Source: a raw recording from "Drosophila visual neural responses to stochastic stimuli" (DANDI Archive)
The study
The authors alter ion channel expression in single neuron types of the fly's motion-detection circuit and ask how the timing of these inputs sets the speed tuning of motion detection. Mi1 neurons are excitatory medulla inputs to the direction-selective T4 cells, which respond to moving light edges.

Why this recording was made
It is one of many from control and manipulated flies, collected to measure neural responses to visual stimuli; it was not chosen for what it shows and may be uneventful. A living female Drosophila melanogaster with RNAi against the calcium channel cacophony in Mi1 is imaged in the optic lobe by two-photon microscopy (930 nm). Mi1 expresses GCaMP6f (brighter when calcium rises). One greyscale fluorescence panel; no structures are labelled. The clip covers 0 to 59.69 s in 195 frames, about 0.31 s apart, each averaging 4 raw frames (1087-1866 of 11576), so faster changes are blurred. Times assume 13 Hz; the series header says 3 Hz, taken to be an error. Stimulus content and timing in this clip are not stored, and the scale is not recorded. Frames appear already motion-corrected, so jumps and black margins can occur; 35 strongly shifted raw frames were moved back. Light smoothing, fixed contrast, gamma 0.9, enlarged 2x; the view may be rotated or mirrored. Horizontal stripes or uniform background flicker are probably stray stimulus light.

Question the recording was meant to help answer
How does Mi1 calcium activity behave over time, and where, during a visual-stimulus session when cacophony is targeted by RNAi in these cells?

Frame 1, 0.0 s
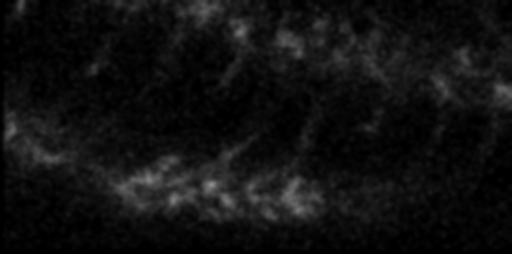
Mi1 neurons carry brightness-increase (ON) signals through the fly's medulla, roughly one cell per column and so one per point in visual space. From other work, each receives photoreceptor signals mainly through L1, whose glutamate inhibits it. A brightening relieves that inhibition, Mi1 depolarizes with graded voltage, and calcium entry drives acetylcholine release onto T4 dendrites in layer M10. Mi1 arborizes mainly in layers M1, M5 and M9-10, linked by a thin axon.

Here GCaMP6f labels two arbor layers, a dense, lumpy band and a patchier one opposite, bridged by faint oblique neurites that are probably Mi1 axons crossing between layers. The lumps are probably columnar arbors or terminals; which band is M9-10 cannot be settled from this frame.

RNAi targets cacophony, the pore-forming subunit of a voltage-gated calcium channel. Losing it should weaken or reshape the calcium signal and perhaps transmitter release, but knockdown strength is not shown, and other channels could compensate.

At this moment GCaMP6f is brightest in part of the dense band and dim in the axons. One frame cannot separate higher calcium from more indicator, more membrane or better focus, so this is only a reference for later changes, not evidence of rest or response.

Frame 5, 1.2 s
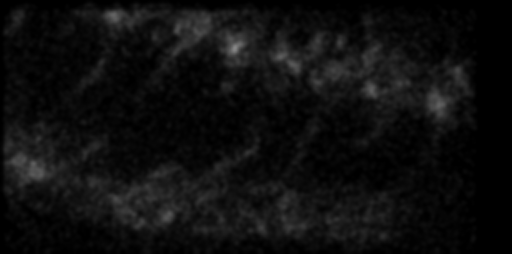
The brain is moving here, so the imaging plane is probably cutting through different parts of the same Mi1 arbors, and a calcium change cannot be cleanly separated from that. The dense band loses most of its bright lumps within the first 0.3 s, while the crossing neurites stay nearly in place and the opposite band keeps much of its signal. Falling calcium in these arbors could explain that step, since GCaMP6f decays over a few hundred milliseconds, but a small change in depth could too.

From 0.6 s the depth explanation gains weight: neurites appear that bend into the edge of the dense band, and the field has been shifted by motion correction. By 1.2 s the band's middle is dim, its far end is brighter, and different patches stand out in the opposite layer. Mi1 processes cannot regrow this fast, so the new shapes are probably neighbouring neurites entering focus. No effect of cacophony RNAi can be read from this.

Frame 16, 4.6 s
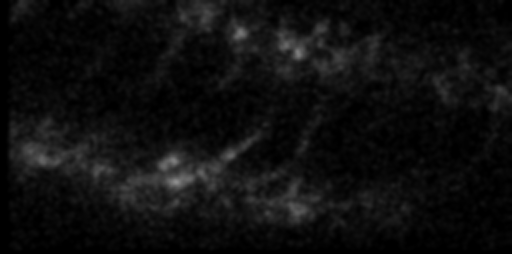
Individual Mi1 columns now give better candidates for calcium signals, because neighbouring arbors change independently while the view stays roughly aligned. In the dense band, one arbor cluster is dim at 3.4 s, bright at 4.0 s and mostly faded by 4.6 s, while the arbor beside it and its incoming neurite do not brighten at 4.0 s. A brief, local calcium rise fits this, since each Mi1 samples about one point in visual space and GCaMP6f can rise and decay within this time. If so, calcium entry persists in at least some Mi1 cells despite cacophony RNAi.

The neighbouring neurite and the arbor it joins brighten together by 2.5 s, dim, then brighten again at 4.6 s, perhaps as calcium rises through one cell. However, the arbor's outline also sharpens at 4.6 s, so a depth shift may contribute. In the opposite layer, one lump stays prominent until 3.4 s, then fades as its neighbour strengthens. Without stimulus timing, none of these changes can be called a visual response.

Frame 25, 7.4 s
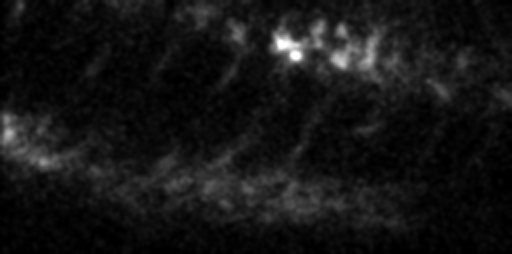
A calcium rise probably begins in one Mi1 cluster and spreads to neighbouring columns, the strongest candidate signal so far. At 7.1 s only the two-lobed cluster and the upright arbor beside it brighten in the patchier layer, to about twice their level at 6.8 s. By 7.4 s the cluster reaches about four times that level, and the diffuse arbors farther along the layer, still dim at 7.1 s, join it. The main lobes were already faintly visible at the same places, so GCaMP6f seems to brighten within existing arbors. Nearby crossing neurites hold their positions and the single arbor on the other side dims, which argues against stray light or a general focus change.

Adjacent columns sample adjacent points in space, so a bright feature moving across the eye would recruit them in turn, though shared spontaneous drive could look similar. The central dense band also gains signal and roughly doubles by 7.4 s, less than the cluster does; those cells' other arbors may lie partly outside this plane, or calcium may rise unequally between compartments. Meanwhile the previously bright neurite and its arbor fade gradually after 4.9 s, consistent with calcium clearance or drift in depth. If this surge is calcium, cacophony RNAi has not abolished it in these cells.

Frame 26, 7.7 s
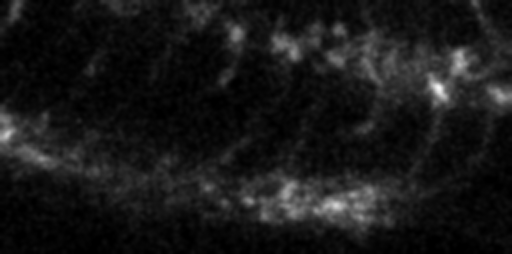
The Mi1 calcium rise probably passes on to columns farther along the array. The cluster that surged at 7.4 s loses more than half its signal, while two flank arbors and a stretch of the dense band reach their highest signal so far. The order cluster, diffuse arbors, flank arbors follows the sequence of columns since 7.1 s, and the dense band's brightest stretch moves the same way, so the change probably runs through whole cells. One newly bright arbor was a faint streak at the same spot, and a thin neurite now runs from it toward the dense band, as if calcium rose through much of one cell.

The cluster's fall is steep, with about a quarter of its extra signal left after 0.3 s, but a fast GCaMP can approach this; a related indicator halves in about 0.28 s in fly L2 neurons (PMC10060165). The cluster's lobes remain dimly visible in place, as clearance predicts.

The tissue may also have moved, because a bent neurite changes outline and a new process enters at the field's edge, but arbor shapes nearer the cluster stay matched. A bright edge crossing neighbouring points of visual space would give this order. Without the stimulus record this remains an inference, and the size of any cacophony effect cannot be read.

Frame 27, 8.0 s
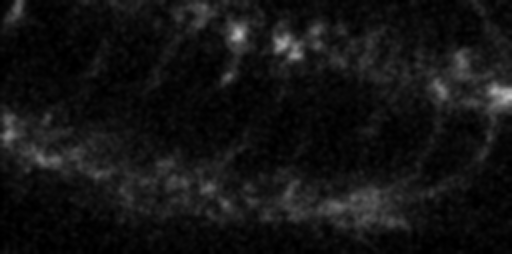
The calcium rise probably reaches the farthest flank columns, completing a pass along the Mi1 array that began at the cluster at 7.1 s. The inner flank arbors fall to about half their 7.7 s signal, along with the granular stretch of the dense band, while the outermost arbor peaks together with a curved neurite reaching toward that band. In the dense band the remaining signal also lies toward the far end, so both layers change in the same order, as expected if calcium rises and clears through whole cells.

The whole pass takes about 0.9 s. A bright edge or object moving across the eye would excite the columns in this sequence, because neighbours sample neighbouring points in space; the stimulus is not stored, so this is only the likeliest reading. Tissue rolling through the focal plane could also sweep brightness along the array, and the bent neurite does almost vanish. However, the cluster and single arbor keep their shapes, and a short oblique process in the dense band keeps its place, which favours calcium.

The cluster and single arbor brighten slightly again, so not every column follows the sweep. If it is calcium, entry despite cacophony RNAi is quick enough to mark each column within a few hundred milliseconds.

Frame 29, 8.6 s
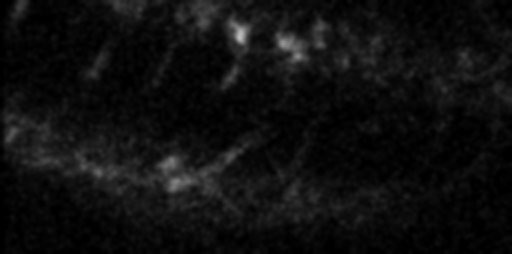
Calcium probably clears from the flank Mi1 columns at the end of the sweep, while a few cells nearer the middle strengthen. The arbors brightest at 8.0 s dim in place by 8.3 s and again by 8.6 s, with their curved neurites and the facing dense band. By then they are about as dim as they were between 3 and 6 s, so the two-step loss is a return to their low resting signal rather than a disappearance. Clearance of calcium after a brief rise explains this without needing the cells to leave the plane, although a small tilt may add to it.

In the dense band, two lumps and the oblique neurite reaching them brighten by 8.6 s. All were faintly present at the same places at 8.3 s, so calcium rising through one Mi1 cell is possible. Yet surrounding granules blur away and other crossing neurites sharpen, which suggests some depth change here.

Two arbor clusters in the patchier layer stay brighter than their neighbours throughout, perhaps through sustained calcium or strong indicator expression. Their persistence argues against uniform dimming, but reveals nothing specific about cacophony RNAi.

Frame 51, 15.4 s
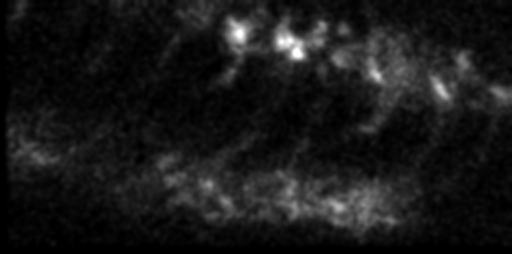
Calcium probably rises across many neighbouring Mi1 columns at the end of this interval, after several seconds in which single cells brightened separately. At 14.2 s one arbor and its neurite stand out alone, both already visible in place throughout, while the adjacent cluster stays dim. By 15.4 s that cluster surges, as do arbors along the rest of the patchier layer and the central and adjoining dense band. Several are brighter versions of structures seen at the same spots earlier. Simultaneous gain in both layers fits whole cells depolarizing together, through shared visual or spontaneous drive.

The opposite flank of the dense band dims, which argues against uniform stray light, but a tilt of the tissue could also produce that pattern, and motion correction has shifted this frame.

In the dense band, the two lumps and oblique neurite fade, return at 10.8 s and fade again, fitting repeated calcium rises or movement through focus. The adjacent cluster's fading and recovery weakens my earlier suggestion of sustained calcium. If the surge is calcium, cacophony RNAi leaves substantial calcium entry.

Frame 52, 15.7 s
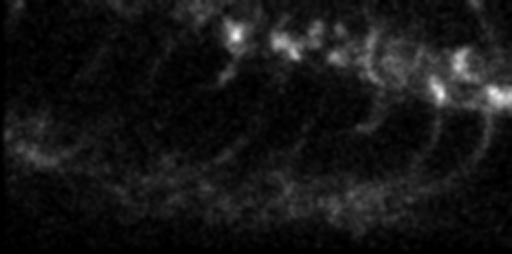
The Mi1 signal moves on toward the flank columns, probably because calcium again peaks later there, as it did between 7.4 and 8.0 s. Three flank arbors brighten in the patchier layer, the outermost to more than twice its 15.4 s signal, and two curved neurites, probably axons, emerge from two of them toward the dense band. One was already a faint trace at 15.4 s. Calcium rising through whole cells would light arbor and axon together like this. The same flank arbors and axons, in the same shapes and places, lit up in the earlier sweep, so these are probably the same cells responding again.

The cluster that surged at 15.4 s loses about a third of its signal in place, and the dense band falls to roughly half, with its last bright stretch toward the flank. Clearance in columns reached first would produce this, although the order is less sharp than in the first sweep, since many columns rose together at 15.4 s.

Fine processes appear among the diffuse arbors and the field has shifted sideways slightly, so some change of plane may contribute. A second pass of a moving stimulus is possible but unproven without its timing. No effect of cacophony RNAi can be read here.

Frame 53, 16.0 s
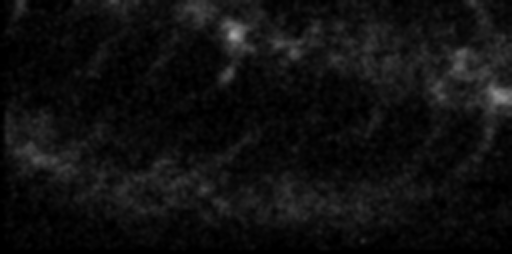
Calcium probably clears from most Mi1 columns, and last from the outermost flank, where the second sweep ends. The cluster, the diffuse arbors and most of the dense band fall back to about their quiet level, and the inner flank arbors lose half or more of their signal. The outermost flank arbor also dims but stays well above its later quiet level, and its curved axon remains visible. That order matches the first sweep, which also finished at the outermost arbor.

The inner flank axon nearly disappears, and the bent neurite and fine processes nearer the middle blur away. Calcium loss could do this because these thin structures were barely visible between sweeps, but movement of the tissue probably contributes, since the field has been displaced sideways for two frames.

The single arbor on the other side dims less than the cluster and remains as bright as any structure in view, so the loss is not uniform dimming of the whole field. Its neurite looks broken into a separate bead, perhaps because part of it left the plane. The brief rise shows that calcium both enters and clears within about a second here if the signal is calcium; it leaves no readable effect of cacophony RNAi.

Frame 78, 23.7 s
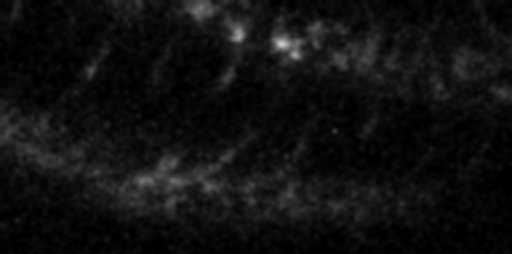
Calcium probably rises in different Mi1 columns at different times, first in the single arbor and then in the cluster. The single arbor and its neurite strengthen in place to a peak between 20.0 and 20.6 s and are already declining at 21.2 s, when the nearby flank of the dense band and another crossing neurite are brighter. The arbor and neurite fall together, as calcium clearing through one cell would predict.

By 22.2 s this arbor has dimmed to its quiet level. The cluster then more than doubles between 22.2 and 22.8 s and is brightest at 23.1 s, with the upright arbor beside it following the same course. It remains bright at 23.7 s, and the stable outline favours calcium, though slow movement of these arbors into the plane would look similar.

The central dense band, where the oblique neurite slanting down from the cluster's side arrives, changes far less over the cluster's rise, so the frames suggest that anatomical pairing more than a shared signal. A separate stretch of that band brightens at 22.5 s and fades by 23.7 s. Changing band texture and variable neurites mean that depth shifts still contribute. If these rises are calcium, cacophony RNAi spares some entry; without controls, any reduction is unreadable.

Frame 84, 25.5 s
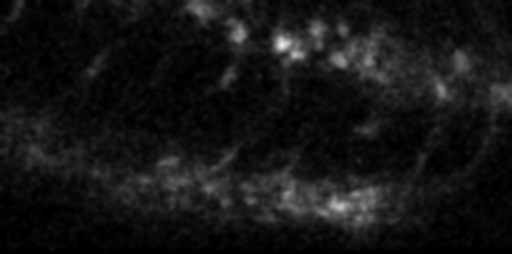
Calcium probably rises first in the outermost flank Mi1 cells and then in columns nearer the middle, the reverse of the order seen near 7.5 and 15.5 s. At 25.2 s the flank arbors brighten abruptly with a curved axon that can now be followed almost continuously into the dense band, where the stretch it joins also gains signal. The same path was faintly visible at 24.0 s and persists dimmer at 25.5 s, so it was already there. Its offset landing supports a slanted pairing of layers, and at last gives a nearly traceable axon.

By 25.5 s the outermost arbor dims, while diffuse arbors nearer the middle and the dense band strengthen. A bright edge travelling in the opposite direction across the eye would produce this reversed order, although two frames are thin evidence and the stimulus is not stored. The single arbor and its neurite hold their places, favouring calcium, though a local tilt could still contribute, since a short process between the layers changes shape.

Earlier, the dense band beside the two lumps peaks near 24.0 s and the cluster at 24.3-24.6 s, so their pairing within the same cells is uncertain.

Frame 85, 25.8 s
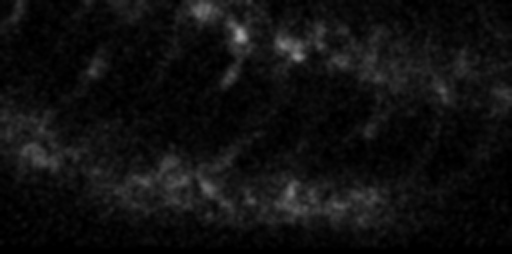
Mi1 cells from the middle toward the flank lose signal in both layers within one frame, probably as calcium clears after the brief rise at 25.5 s. In the dense band, the brightest lump of 25.5 s fades to a faint patch at about the same place and its granular surroundings dim. The diffuse arbors, the cluster and the flank axon dim as well. Most of these fall to roughly half within 0.3 s, which GCaMP6f can probably follow, since a related indicator halves in about 0.28 s in fly L2 neurons (PMC10060165). Loss in both layers fits whole cells repolarizing together.

The single arbor holds its signal, and its neurite now joins it more continuously, so the loss is not uniform dimming. That neurite's clearer path, and the short process between the layers turning from flat to steep, suggest that the plane also shifted a little.

One frame of brightness per column is what a passing edge would give in an ON cell that returns quickly to rest, so the brevity of this event does not count against a moving stimulus. Nothing here confirms one either, and no effect of cacophony RNAi is readable.

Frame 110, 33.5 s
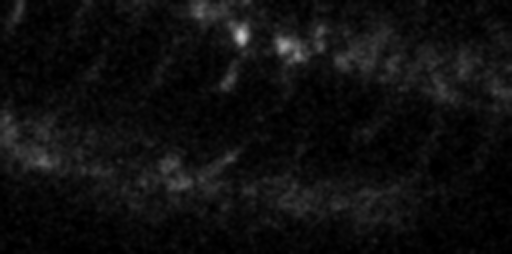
Mi1 cells near the middle regain signal while the neighbouring dense band stays mostly weak, so calcium probably differs among columns, with depth shifts superimposed. Both layers dim by 28.3 s. The cluster recovers to a first peak near 29 s, dips, and is strongest at 31.7 s, when the single arbor also reaches a strong peak and the diffuse and inner flank arbors gain signal. Both structures keep their place through the dip, so calcium clearing and re-entering is plausible, and the shared peak could reflect a drive common to these columns. Even between peaks the cluster now rarely falls to the level it had before 22 s.

At 31.1-32.3 s a faint neurite runs from beneath the cluster toward the oblique neurite that enters the central dense band, which strengthens the cluster-to-band pairing as anatomy. Their signals still differ: the oblique neurite's two lumps are brightest near 29 s and do not follow the cluster at 31.7 s, perhaps because compartments differ or focus drifts.

The flank axon is visible at 27.1 and 31.1-32.3 s, but the band stretch it approaches is weak at 31.1 s, so axon brightness does not reliably predict terminal brightness. The dense band's loss of granules favours a depth contribution, and no cacophony effect can be isolated.

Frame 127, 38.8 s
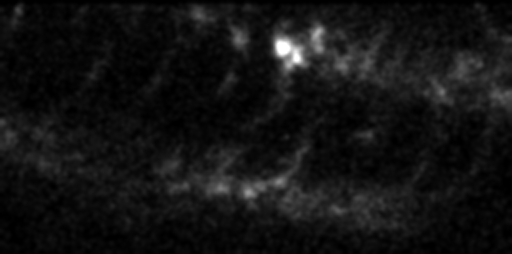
Calcium probably surges in one Mi1 cluster at the end of this interval, after a rise in the columns beside it. Between 37.8 and 38.8 s the cluster's two lobes nearly double in signal without changing outline or place, and the upright arbor beside them gains as much. The single arbor, which had faded in place by 36.9 s, recovers little, so this is not a field-wide gain. Indicator already in these arbors reporting local calcium entry fits best. If so, cacophony RNAi still leaves a large rise here.

A neurite beneath the cluster brightens too, curving toward the oblique neurite at the central dense band, which strengthens their anatomical pairing. Yet the two lumps it should reach do not brighten with the cluster, so a rise through the whole cell is not established.

The diffuse arbors beyond the cluster brighten earlier, at 37.2 s, to about three times their 36.6 s signal. The bent neurite and the band stretch it joins rise in the same two frames, and the neurite slants toward those columns, so both layers of these cells may have taken up calcium together. The outermost flank arbor follows at 37.8 s, as in the earlier outward sweeps but much more weakly. The band also turns from diffuse to beaded, so a depth shift probably contributes.

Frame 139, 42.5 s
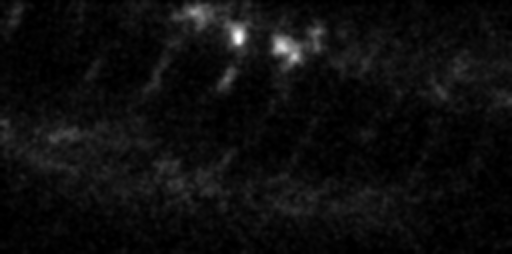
Calcium probably falls and rises again in the Mi1 cluster while its neighbour follows a different course. The cluster dims in place from 38.8 to 40.0 s, regains its earlier brightness by 41.5-41.8 s, then fades; the upright arbor beside it follows the same pattern. The single arbor instead strengthens from 40.0 s together with its neurite bead, peaks near 41.2 s, dips by about 40 percent at 42.2 s and recovers by 42.5 s, just as the cluster is falling. Stable outlines and different timing in adjacent columns favour separate calcium signals, and the paired arbor and bead fit a rise spreading through one cell.

The cluster's second peak brings back only a trace of the neurite beneath it and no matching gain in the central dense band. The neurite's clarity at 38.8 s therefore probably owed something to focus, as did the beaded band, which became diffuse by 39.4 s.

Flank arbors, their axon and a band stretch brighten together at 41.8 s but fade by 42.5 s, so either calcium or tilt is possible. Repeated rises suggest that calcium entry persists despite cacophony RNAi, without showing whether it is reduced.

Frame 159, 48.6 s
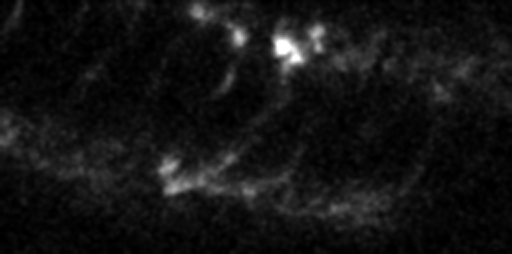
The Mi1 cluster probably enters a sustained high-calcium state, and its likely partner in the dense band brightens only later. The cluster brightens in place again after 42.5 s, together with the single arbor, which reaches its peak at 43.1 s. The two then part: the single arbor and its neurite fall to a third of that peak by 43.7 s and stay low until about 46.8 s, while the cluster holds and drifts slightly higher through 48.6 s. Adjacent columns therefore probably carry separate calcium signals after a shared rise. Prolonged or repeated visual drive could hold calcium up, as could slow clearance or an unhealthy cell; the brightest lobe is near display saturation, so smaller fluctuations may be hidden.

The axon beneath the cluster stays faintly traceable, and by 48.6 s it runs almost continuously into the oblique neurite and its two lumps, making this anatomical pairing the most convincing so far. Those lumps are dim until about 47 s, begin to rise by 47.7 s and then double by 48.6 s. Calcium could rise late in this terminal, but the bent neurite and beaded band sharpen at 47.7 s, so refocusing probably contributes. Any role of cacophony RNAi in this difference between layers needs controls.

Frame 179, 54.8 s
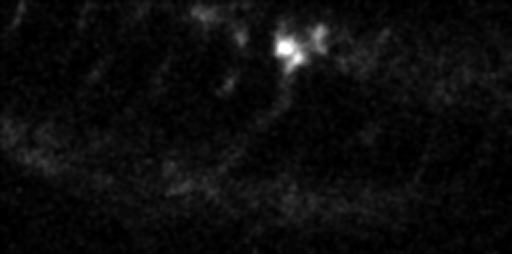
Calcium probably falls across most Mi1 columns by 53.8 s, after a second burst of activity, while the cluster keeps its high signal, now for over 11 s. At 50.2 s the diffuse arbors, the single arbor and the two dense-band lumps brighten together. The single arbor and its neurite stay mostly strong until 52.6 s, then drop together, as calcium clearing through one cell would predict. A bright spot at the far end of the dense band appears from 50.8 s and fades by about 53 s. Diffuse arbors and the dense band then weaken, perhaps because these cells lose a shared drive, although a change in depth could contribute.

The two lumps fade by 49.5 s, recover partly at 50.2 s and are dim by 53.5 s, while the cluster hardly changes. Their probable axon remains traceable at 54.8 s and is on average brighter than before 49 s, so loss of focus alone is a less complete explanation. If these are one cell, its two layers hold different calcium levels, perhaps through local channels or clearance. The brightening axon could mean calcium still building in this cell, hidden in the saturated lobe, or the cell drifting slowly into the plane. Persistence could equally mean abnormal calcium handling; without controls, it cannot be tied to cacophony RNAi.

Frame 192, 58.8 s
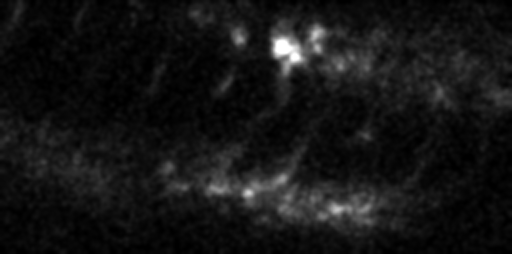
Calcium probably rises in Mi1 cells neighbouring the cluster late in this interval, but a depth shift helps to reveal them. The bent neurite and the beaded band stretch it joins are absent at 56.6 s, stand out at 57.5 s and hold their outline through 58.8 s. Their abrupt appearance favours refocusing. By 58.8 s the granular band beside them brightens, along with diffuse arbors beyond the cluster, toward which the bent neurite faintly points. A shared rise in both layers of these cells could explain that. The opposite flank of the band fades after 57.5 s, so the gain is local, though tilt could also do this.

The cluster stays bright throughout, now for about 15 s. At 56.6 s its axon is almost continuous to the two dense-band lumps, which are far dimmer than the cluster. This supports one cell with unequal signal between layers, from calcium, indicator amount or partial focus. Without controls, neither this nor the persistence can be tied to cacophony RNAi.

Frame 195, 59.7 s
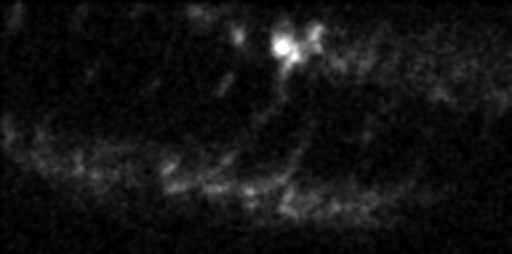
Calcium probably falls in the Mi1 cells neighbouring the cluster, ending the rise I suggested at 58.8 s. The brightest lump in the granular band holds until 59.1 s, then fades in place by 59.7 s, a gradual decline that GCaMP6f clearance could produce, and the diffuse arbors beyond the cluster weaken too. The bent neurite blurs at 59.1 s, but by 59.7 s its outline is sharper again while it and the beaded band remain dimmer. Poor focus alone therefore explains that loss less well.

Some tilt is still likely, because the opposite flank of the dense band turns from diffuse to granular and short processes sharpen in its centre as the granular stretch fades.

The cluster's main lobe stays near saturation, now for about 16 s, although its smaller lobe dims slightly. Its axon remains faintly traceable toward the central band, with no comparable signal there. That contrast persists, but without control flies it cannot be assigned to cacophony RNAi.

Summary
Mi1 neurons relay brightness increases through the medulla to T4, about one cell per column. From other work, graded depolarization lets calcium in, driving acetylcholine release. Here GCaMP6f labels two Mi1 arbor layers joined by slanting axons.

Three brief waves cross the columns early on. Between 7.1 and 8.0 s brightness passes from the cluster to the outermost flank, in order and in both layers. A second wave at 15.4-16.0 s runs the same way in the patchier layer, and a weaker one at 25.2-25.5 s runs in reverse. Moving visual features probably recruited neighbouring cells in turn, although tissue rolling through the plane could add to it. Between waves, single arbors rise separately, such as the single arbor at 20.0-20.6 s.

The cluster then climbs in steps. It doubles at 22.2-22.8 s, nearly doubles again at 37.8-38.8 s, dips, and stays bright from about 43 s to the end. The single arbor rises and falls on its own course, strong at 41.2, 43.1 and 50.2-52.6 s. The dense band changes in patches and does not follow the cluster's sustained rise.

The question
The movie answers this partly. Mi1 signal is patchy: it can pass rapidly across columns, differ between neighbours for seconds, or persist for about 16 s in one cluster. Calcium entry therefore probably persists despite cacophony RNAi. The best evidence is the ordered wave at 7.1-8.0 s and the cluster's rise with unchanged outline at 37.8-38.8 s.

The movie cannot show whether entry is reduced, slowed or visually driven. Comparison clips do not settle it. All three RNAi flies give dimmer bright arbors than all three control flies in the file's units (484-750 against 1764-5549), but gain, laser power and expression are unknown. Changes relative to baseline overlap, at 1.6-2.2 fold in RNAi flies and 0.8-3.1 fold in controls. Arbors in two control flies and one other RNAi fly cycle at about 10 s, perhaps a stimulus rhythm; this fly shows no such rhythm beyond chance, but its stimulus may differ.

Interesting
1. Waves cross both layers within a second, twice toward the flank and once back. A moving edge sampled column by column is the likeliest cause. Confidence is moderate for the order at 7.1-8.0 s, lower for the later waves. Repeating known moving edges in both directions, with a calcium-independent red marker, would test it.

2. The cluster's signal persists about 16 s, far beyond GCaMP6f decay. Control arbors can also stay elevated that long, but only this cluster gains four- to five-fold from start to end; control arbors gain at most about 1.5-fold. Its probable axon is much dimmer at 7.4 s than at 38.8 or 48.6 s although the cluster is nearly as bright, so slow drift into the plane is a serious alternative to sustained drive, slow clearance or damage. Volumetric imaging with a red marker, in darkness and in control flies, would test this.

3. The cluster's probable axon reaches two dense-band lumps (48.6, 56.6 s), which brighten only briefly while the cluster stays bright. Calcium may be handled separately in each layer, perhaps by different channels, but unequal indicator or focus remains possible. Confidence is low to moderate. Single-cell labelling with simultaneous imaging of both layers, with and without RNAi, would test it.

